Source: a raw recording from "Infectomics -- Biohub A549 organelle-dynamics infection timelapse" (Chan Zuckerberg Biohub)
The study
Live A549 human lung adenocarcinoma cells carrying a fluorescent organelle reporter were filmed on Mantis, a combined label-free and light-sheet microscope, either uninfected or infected with Zika or dengue virus. The collection was made to follow organelles during infection; with this marker, the listed conditions are uninfected control and dengue virus (MOI 5), 12 fields each.

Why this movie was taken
It is one uninfected control field, well B1, with no virus or vehicle added. Top panel: fluorescence, green = TOMM20 (mitochondria). A viral sensor (magenta) is listed, but this well shows only background there, so its cells appear to lack it; no channel reports infection. Bottom panel: label-free phase of the same field, one plane. 33 frames, 28.3 min apart, from 3.5 to 18.58 h after the other wells were infected (taking the archive's time as that of the first frame); 0.178 µm per pixel. Fluorescence was not recorded in frame 29. It is a projection that may not span the full cell depth, shown at gamma 0.7 with fixed contrast; the brightest parts can saturate. Bleaching, drift and focus are uncorrected. Fields of one well may overlap. The recording was not chosen for its content and may be uneventful.

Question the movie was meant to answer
How do the mitochondria and the cells look and behave over these hours without virus?

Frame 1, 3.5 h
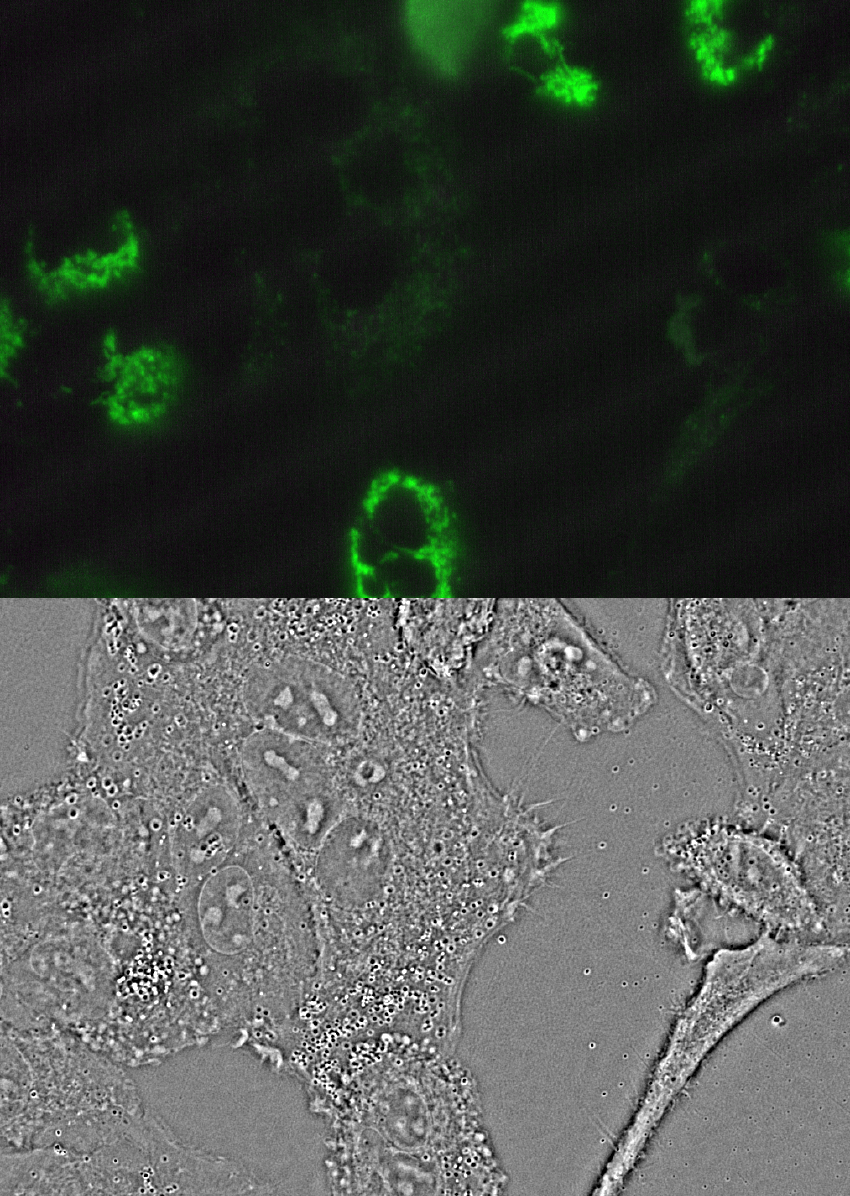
These are A549 cells, a lung adenocarcinoma line with alveolar type II-like features, growing as a loose epithelial patch with free edges. TOMM20 is a receptor of the outer-membrane import complex, so the reporter outlines mitochondria, which in healthy cells keep fusing, dividing and moving along microtubules as they supply ATP and metabolites. With no virus here, the movie sets the baseline of mitochondrial shape, cell movement and turnover against which dengue effects can be judged.

The cells are attached and in interphase where nuclei can be seen, with smooth envelopes and prominent nucleoli. Reporter level varies greatly between neighbours: a few cells have bright mitochondria packed around the nucleus, while the large central cell or cells, with several nuclei, show only a faint network. This probably reflects uneven expression rather than mitochondrial content. Crowding hides individual tubules, so fusion state is hard to judge. A thick, rough-textured body at the upper edge shows diffuse signal with no tubules and no visible nucleus. It may be a dead or dying cell, or a live one out of focus, so its signal should not be read as mitochondria.

Many cells hold refractile granules, possibly lipid droplets, lamellar bodies or endolysosomes. The central patch extends spiky protrusions or retraction fibres into open space, while across the gap a ruffle-edged cell touches a long spindle-shaped one, suggesting motility that later frames can test.

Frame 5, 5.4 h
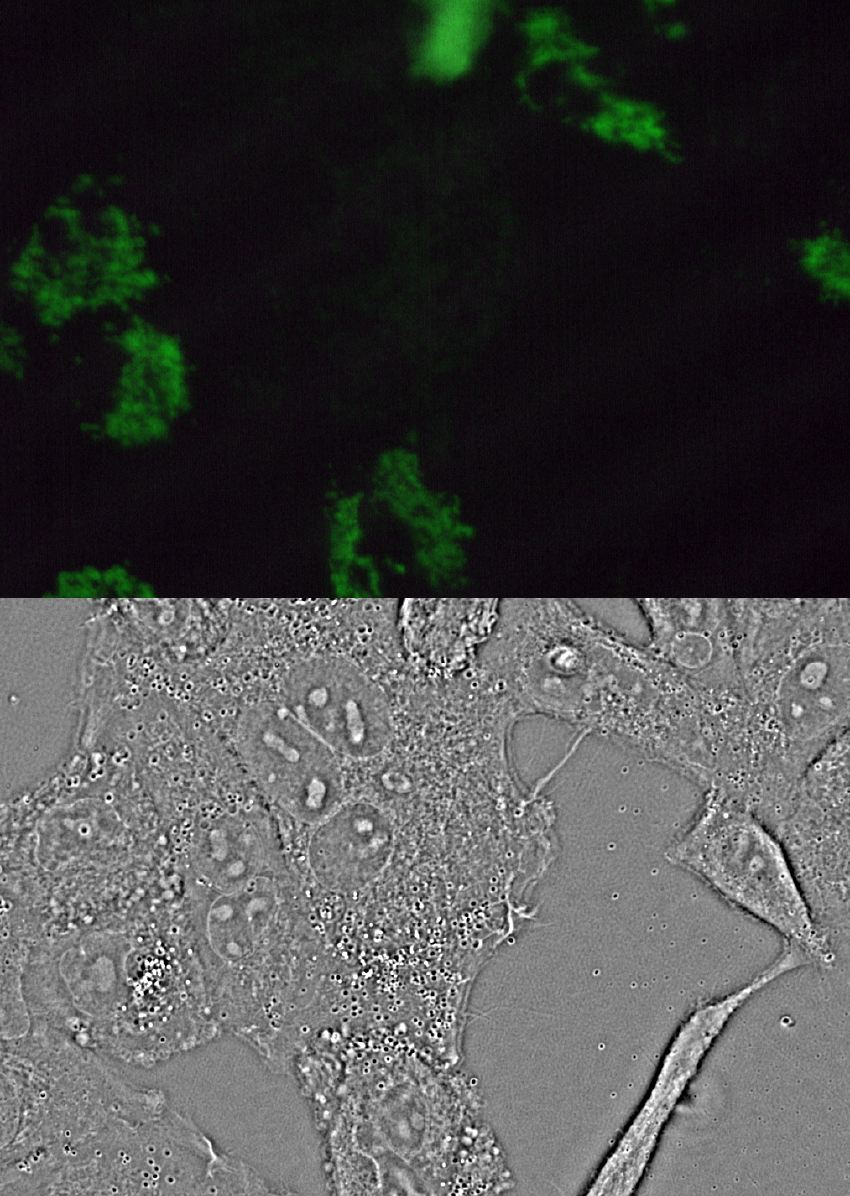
The cells are remodelling their free edges and contacts while their mitochondria stay perinuclear. The small, brightly labelled cell at the top of the gap spreads toward the opposite patch and by about 4.0 h already touches it at one corner; the contact broadens by 4.4 h, so a cellular bridge now closes the upper gap. Its mitochondria move and stretch along the same axis, probably carried with the cell body and along microtubules. Behind it a thin strand still ties it to the central patch, probably a retraction fibre left as adhesions released unevenly. The bridge's smooth concave edges suggest actomyosin tension between anchor points.

Across the gap, the spindle cell's broad end narrows to a thin tether on its ruffle-edged neighbour, which looks smooth and angular at 5.4 h. The rough body at the upper edge keeps exactly the same texture while every neighbour changes, which favours a dead or inert cell over a living one.

Between 4.9 and 5.4 h mitochondria in most cells dim to about half and blur together, and crescents fill in over nuclear areas. The inert body's signal hardly falls over the same interval, so this is most likely a focal change, and I would not read it as TOMM20 loss or network remodelling. No new division or death is visible.

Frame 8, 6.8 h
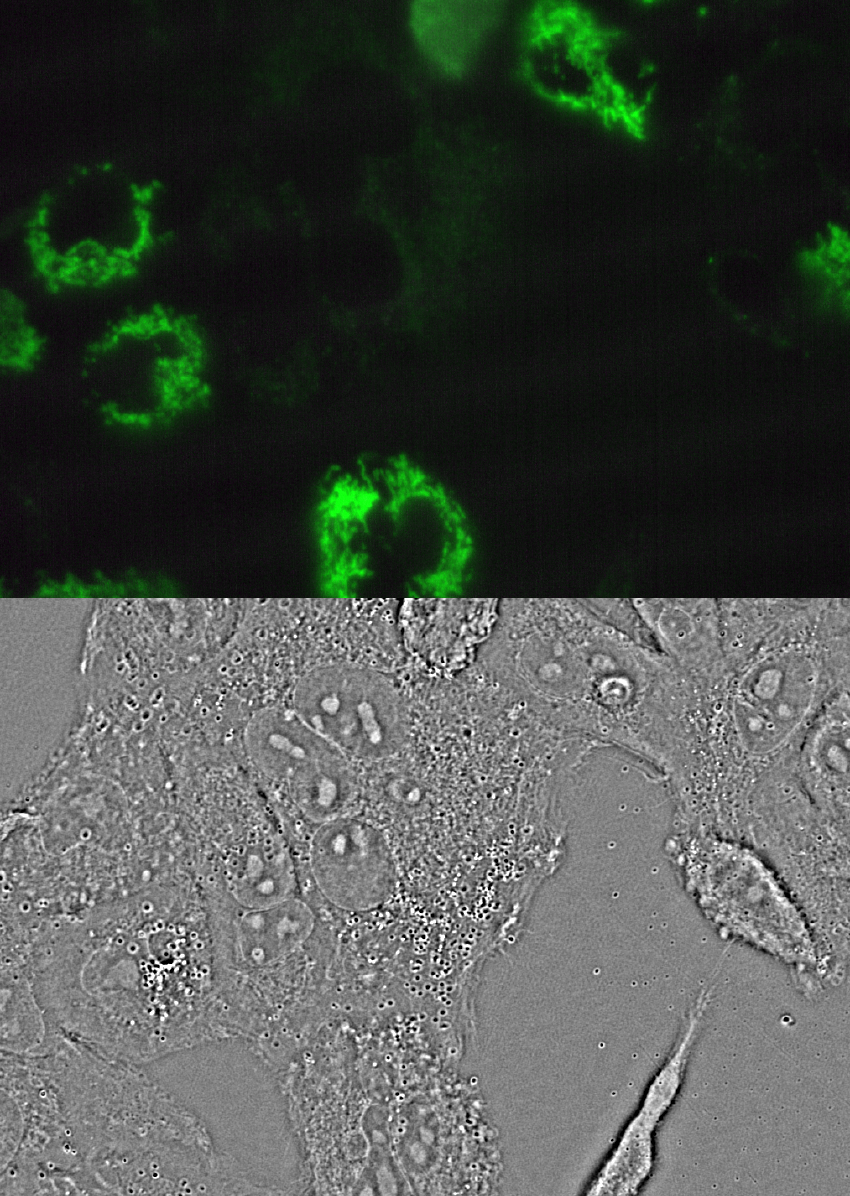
The cells keep remodelling their free edges. By 5.9 h the small notch at the upper gap, spanned by the strand, has filled with granular cytoplasm from the central patch, so the two patches now share a broad margin. That is faster than growth could explain and fits lamellipodial spreading, perhaps guided by the strand, which was therefore not simply a remnant.

The spindle cell does the opposite: its contact with the neighbour across the gap thins, and by 6.8 h its tip has drawn back to a fine thread. Contractile withdrawal as adhesions release is likely. The neighbour's surface turns rough and ruffled at the same time, perhaps because tension on it has dropped.

Mitochondria brighten and sharpen in most cells at once at 5.9 h, which supports the focal reading of the earlier dimming. They form crescents and rings around dark nuclei, with short tubules reaching outward from the lower cell. I see no convincing network-wide fragmentation, division or death.

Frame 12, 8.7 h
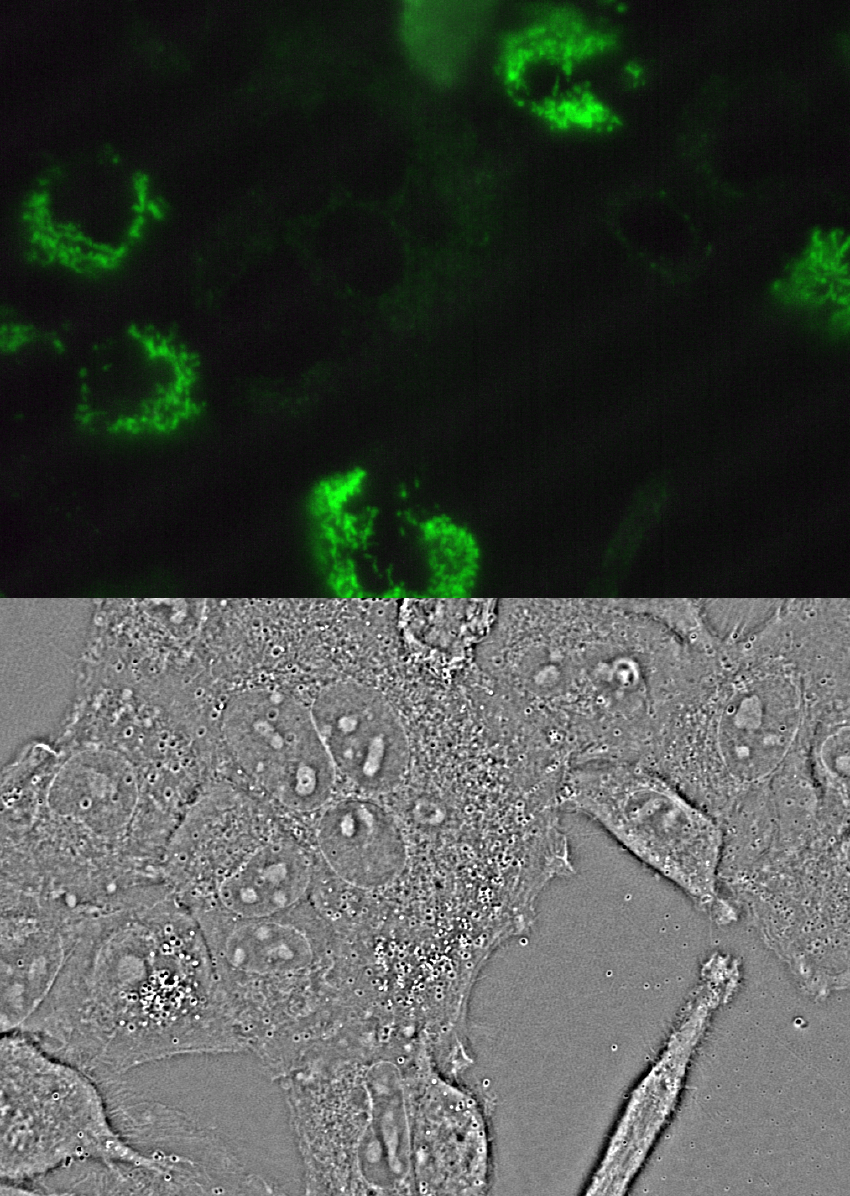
The cells at the gap are cycling through contraction and re-spreading, while one cell at the lower left very probably enters mitosis. That cell's nucleus still has a clear envelope at 7.7 h, none can be made out at 8.2 h, and by 8.7 h the flat cell has abruptly drawn in and thickened. Short curved bars inside it are probably condensed chromosomes, and the fine strands left on the substrate fit mitotic retraction fibres. No cleavage is visible yet, and its reporter is too faint to follow mitochondria.

The ruffle-edged cell rounds up around 7.3 h, smooths by 7.7 h, then elongates along the gap's upper margin, reaching the central patch by 8.7 h. Its faint mitochondrial ring travels with its nucleus, whose nucleoli stay visible. Rounding without division suggests released adhesions, then renewed protrusion, probably driven by actomyosin and actin assembly respectively. The spindle cell's withdrawal was temporary: its thread becomes a broad, blunt tip by 8.2 h that advances toward the same neighbour without clearly touching it.

The bright cell at the upper edge loses its mitochondrial tail, gathering it into a perinuclear crescent. In the lower cell or cells, two mitochondrial masses separate around the nuclear area, with a few tubules between. This looks like repositioning, not fragmentation.

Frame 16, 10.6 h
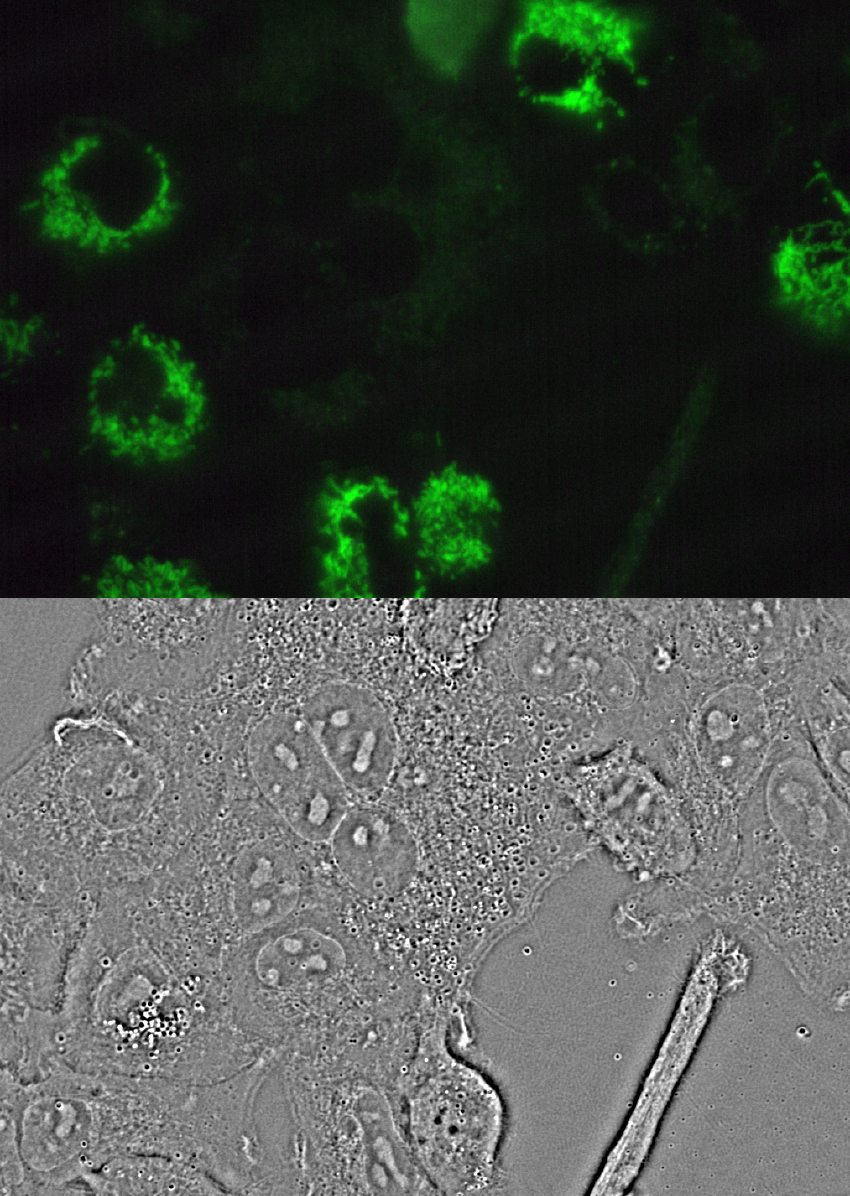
The lower-left cell very probably completes division, the first seen in this movie, so its earlier thickening was mitotic rounding. At 9.2 h two rounded cells abut at the field edge, the clearly visible one smaller than the parent and rough with blebs. By 9.6 h both lie flat, with two small interphase nuclei side by side. The visible daughter's nucleus grows from about 8 to 11 or 12 µm by 10.1 h and regains nucleoli, as expected when chromatin decondenses and the envelope expands. The daughters then cover most of the open space there, probably by lamellipodial spreading. Their reporter is too faint to show how mitochondria were shared. At 10.1 h a bright cell at the lower field edge bulges up with radiating fibres, then flattens by 10.6 h; too little of it is in view to say whether it divided.

The two lower mitochondrial masses belong to two neighbouring cells, settling the earlier doubt. One keeps an arch around its elongated nucleus; the other draws up into a thick bulge at the gap edge, its mitochondria filling a compact disc. This could be another contraction cycle or pre-mitotic rounding.

The spindle cell reached its neighbour at about 9.6 h, but the neighbour then drew away and roughened by 10.6 h; contact may have triggered that retraction.

Mitochondria close a crescent into a ring in the granule-rich cell and extend clear long tubules in the right-edge cell, arguing against general fragmentation. No death is visible.

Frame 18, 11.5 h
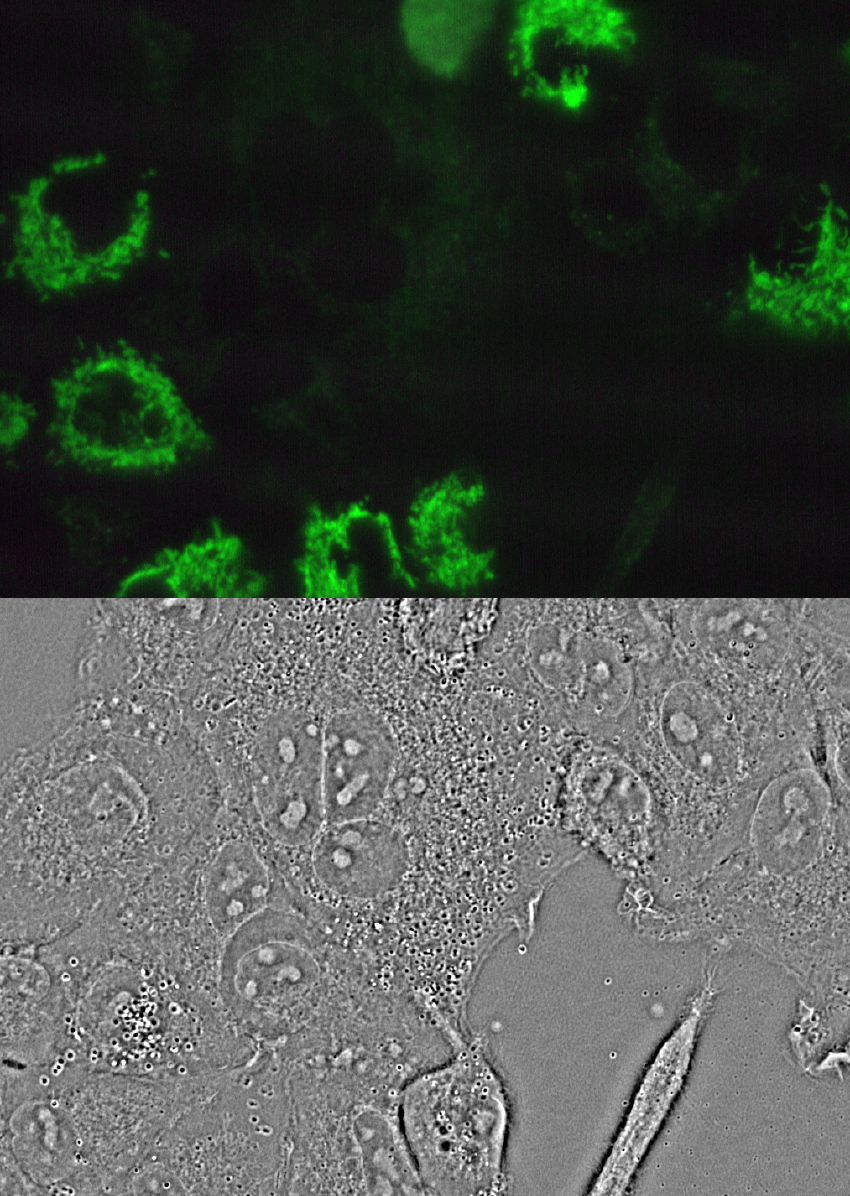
The contracted cell at the gap edge now looks like an interphase cell in a contraction cycle, which weakens the mitotic option. Its mitochondria open from a filled disc into a C around a dark, probably nuclear, area by 11.0 h, and it stays thick, with a tapered process still anchoring it to the central patch.

At the left field edge, a cell beside the granule-rich one may have divided. Its large nucleus, about 12 µm long, was last clear at 10.1 h; none could be seen at 10.6 h, thick borders met there at 11.0 h, and a small, granular nucleus of about 7 µm lies there at 11.5 h, with mitochondria next to it. A shrunken new nucleus fits a daughter, but most of the event is out of view.

The spindle cell withdraws again: its blunt front narrows to a point trailing fine threads toward the opposite margin, probably retraction fibres left as adhesions release. The ruffle-edged neighbour becomes more compact with its nucleoli still visible, while a new ruffle appears farther along the gap's right margin. Protrusion and contraction thus continue locally.

In the granule-rich lower-left cell, mitochondria complete a ring and also skirt a small hole that roughly matches the refractile cluster, so those vesicles probably exclude them. The granules spread slightly. Short tubules remain visible, without general fragmentation or death.

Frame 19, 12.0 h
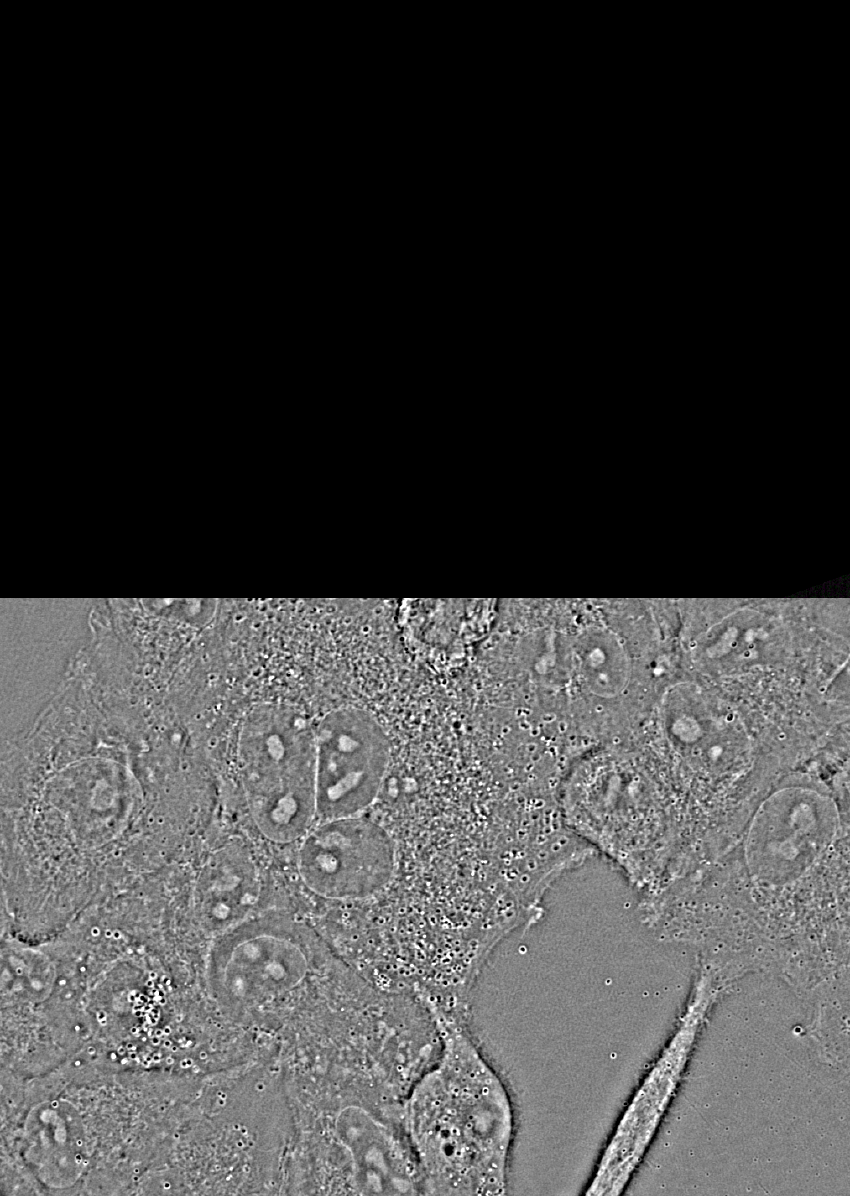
The cells at the gap swing from ruffling back to spreading. The ruffle-edged cell and its neighbours along the gap's right margin flatten as their upright ruffles subside into broad, thin lamellae, a change probably driven by actin assembly and new adhesions. The spindle cell's fine trailing threads give way to a blunter tip that now appears to meet this advancing margin. Renewed contact may therefore owe as much to the neighbour's spreading as to the spindle cell's own advance.

The contracted cell at the gap edge becomes flask-shaped, its process to the central patch thickening into a smooth, tapered neck. Its nucleus remains visible with a nucleolus, further supporting interphase contraction and re-spreading rather than mitotic entry. Other nuclei also keep their envelopes and nucleoli, and no division or death is visible.

Fluorescence is absent from this frame, so the missing TOMM20 signal says nothing about mitochondrial loss or shape.

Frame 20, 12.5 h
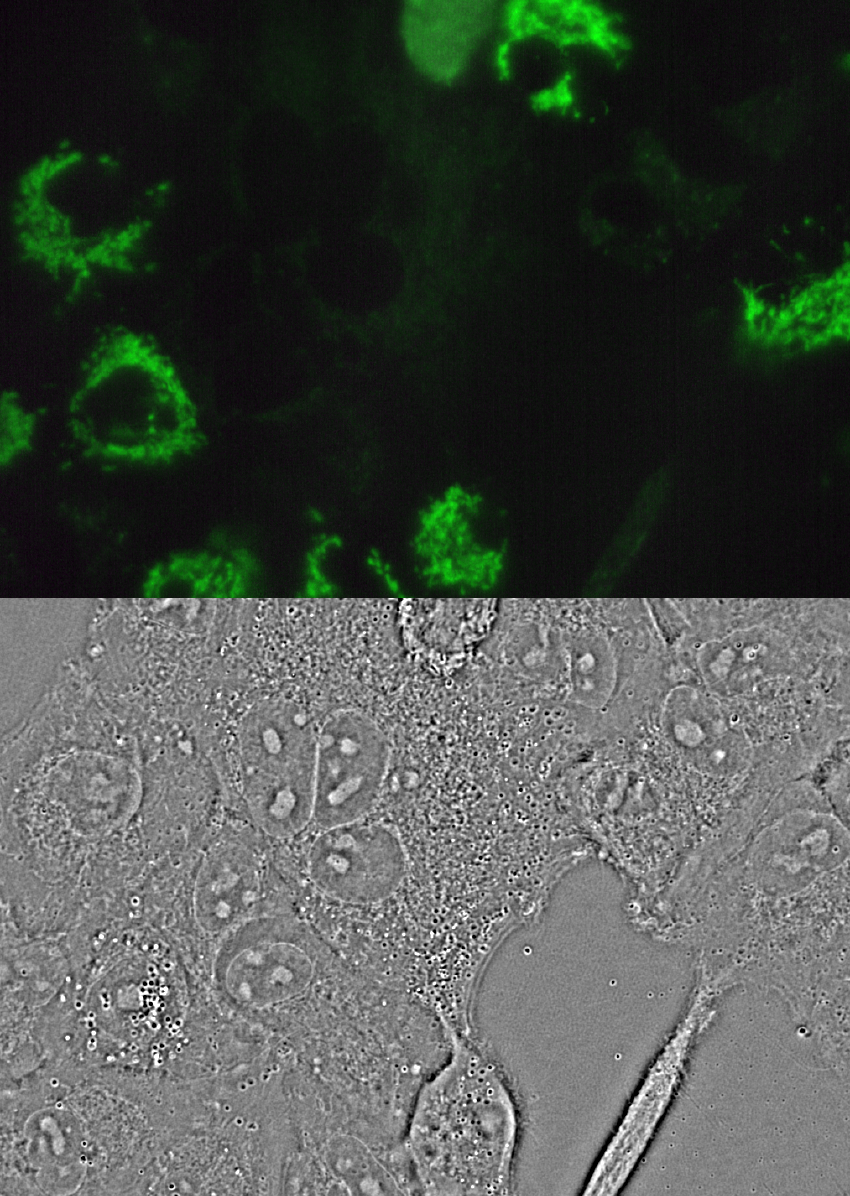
The gap-edge cell keeps contracting away from the central patch rather than re-spreading into it: its tapered neck thins to a narrow stalk while the cell body broadens. Cortical tension acting against a remaining adhesion is a likely cause. Its mitochondria stay packed in the body around a dark, probably nuclear, notch, with none evident in the stalk.

The ruffle-edged cell across the gap continues to flatten, its steep upper border softening into thin lamella. The spindle cell still touches that margin through a frayed tip, so this contact has lasted at least one more interval.

With fluorescence back, the mitochondria are bright and perinuclear as before the gap in recording. The granule-rich cell keeps its ring, with a few small mitochondria inside it beside the refractile granules, which are now scattered more widely over the nuclear area. The right-edge cell still has fine tubules. I see no network-wide fragmentation, division or death.

